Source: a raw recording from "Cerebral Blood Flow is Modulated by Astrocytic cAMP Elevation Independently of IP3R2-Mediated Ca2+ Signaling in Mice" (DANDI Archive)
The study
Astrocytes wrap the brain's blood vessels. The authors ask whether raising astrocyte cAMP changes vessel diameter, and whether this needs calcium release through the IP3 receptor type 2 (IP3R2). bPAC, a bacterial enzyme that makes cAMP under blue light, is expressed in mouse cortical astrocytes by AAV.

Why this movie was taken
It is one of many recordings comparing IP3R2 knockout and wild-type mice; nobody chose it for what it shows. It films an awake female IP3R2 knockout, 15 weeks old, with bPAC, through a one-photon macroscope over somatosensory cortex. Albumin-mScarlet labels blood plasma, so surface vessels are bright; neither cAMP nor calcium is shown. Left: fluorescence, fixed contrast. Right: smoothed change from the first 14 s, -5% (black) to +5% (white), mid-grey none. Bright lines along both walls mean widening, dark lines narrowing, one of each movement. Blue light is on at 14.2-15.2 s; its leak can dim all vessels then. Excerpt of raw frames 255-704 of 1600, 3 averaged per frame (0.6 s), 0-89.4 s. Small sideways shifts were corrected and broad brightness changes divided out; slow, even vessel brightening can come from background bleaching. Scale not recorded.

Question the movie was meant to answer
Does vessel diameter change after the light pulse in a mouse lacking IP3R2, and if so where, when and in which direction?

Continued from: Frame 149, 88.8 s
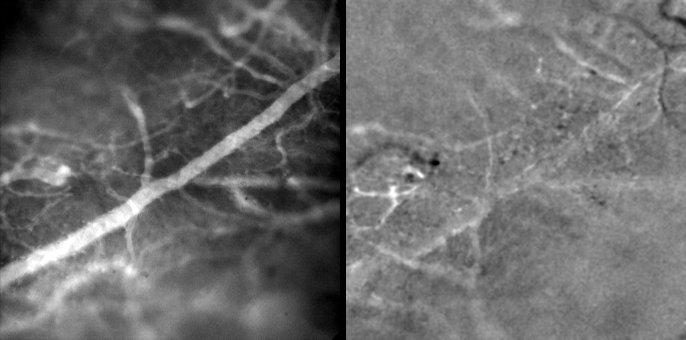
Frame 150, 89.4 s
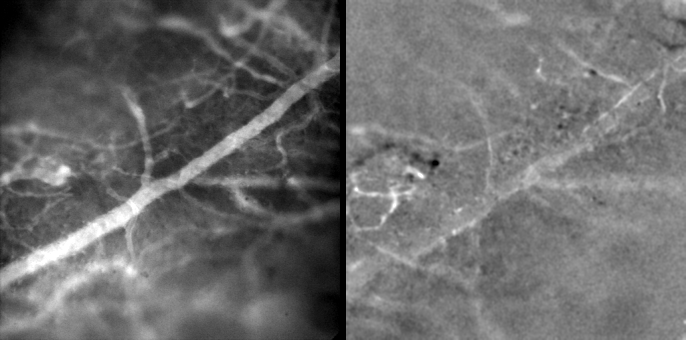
The winding vessel reverses again within 0.6 s. Just beyond its crossing with the trunk it goes from thin and dark to bright, while its upper stem stays partly dark but weaker. The crossing turning first, with the stem following, is the usual order in this vessel. Shifting red-cell content probably contributes more than a change in tone, and the uneven switch argues against one uniform calibre change.

The trunk brightens across its lumen where the opposite side branch joins, and that branch brightens too. The upper trunk has a line mainly along one wall and is about 2% wider, no more than it varied before the light. This could be the start of another dilation, or simply more plasma signal; without clear paired lines I would not call it a response. The upper vessel stays bright near the trunk, as it has since about 82 s.

At the end of this excerpt, about 74 s after the pulse, this knockout has shown repeated brief dilations of the trunk, probably a pial artery, but no sustained dilation or constriction attributable to astrocyte cAMP. A brief contribution remains unproven without matched controls.

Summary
The trunk and its two side branches are probably a pial arterial tree. They widen and recover together within seconds, along both walls. In awake mice arteries dilate within a few seconds and veins over tens of seconds (PMC8802326). The winding vessel crossing the trunk is probably a venule, because it carries separate streams side by side and its changes pass from the crossing toward its broad stem. Blood in the upper vessel runs to the trunk's edge, but its signal does not appear in the trunk's lumen. Flow is not measured directly, so these identities remain provisional.

Before the pulse, the upper trunk varied from 3% narrower (3.0 s) to 2% wider (about 10 s). After the light (14.2-15.2 s) it widened by 7% at 15.6 s and was nearly back by 18.0 s. It stayed within about 3% until 30 s, then widened by 6% (33.0 s), 5% (36.6 s), 3% (47.4 s), 6% (53.4 s), 8% (61.2 s), 9% (72.0 s) and 14-16% (78.0-79.8 s), returning near baseline each time. The lower trunk changed less. The winding vessel alternated every few seconds from before the light to the end, without a fixed phase to the trunk.

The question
Partly answered. The probable artery dilated briefly, starting by 15.0 s and peaking at 15.6 s at about 7% in its upper stretch and 4% lower down, without IP3R2. No sustained dilation or constriction followed. Later dilations were as large or larger, so one trial alone cannot separate the first from spontaneous activity.

Other recordings strengthen the timing. A surface vessel widened within about 2 s of the pulse in another recording of this mouse (about 12%), in two other knockouts (about 14-17%, one with large baseline swings) and in one wild type (about 16%), but not in a second wild type. A brief light-timed dilation therefore does not need IP3R2. All these mice carry bPAC, so cAMP cannot be told apart from startle, movement or a response to the light itself.

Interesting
First, the trunk's dilations recur and grow, the largest starting as the tissue shifts slightly at 77.4-78.0 s. Movement-linked arterial dilation is likely, since even short whisking bouts dilate pial arteries (PMC8802326); I am confident of the recurrence and moderately of the cause. Face and locomotion tracking, with a no-bPAC light control, would test it.

Second, the winding vessel brightened about every 3.6 s before the light, less regularly later, and its branches supply distinct streams. Its lack of a consistent lag to the trunk argues against simple coupling. Confidence that it is a venule is moderate. Line scans of flow direction would settle both vessels' identities.

Third, the upper vessel was mostly bright until about 44 s, mostly dark from 45 to 78 s, then bright again, and whole loop segments switched too. This probably reflects uneven red-cell partitioning, perhaps with brief stalls; confidence is moderate, and a link to the light is unproven. Labelled red cells imaged at high speed would separate red-cell content from stalls and calibre.

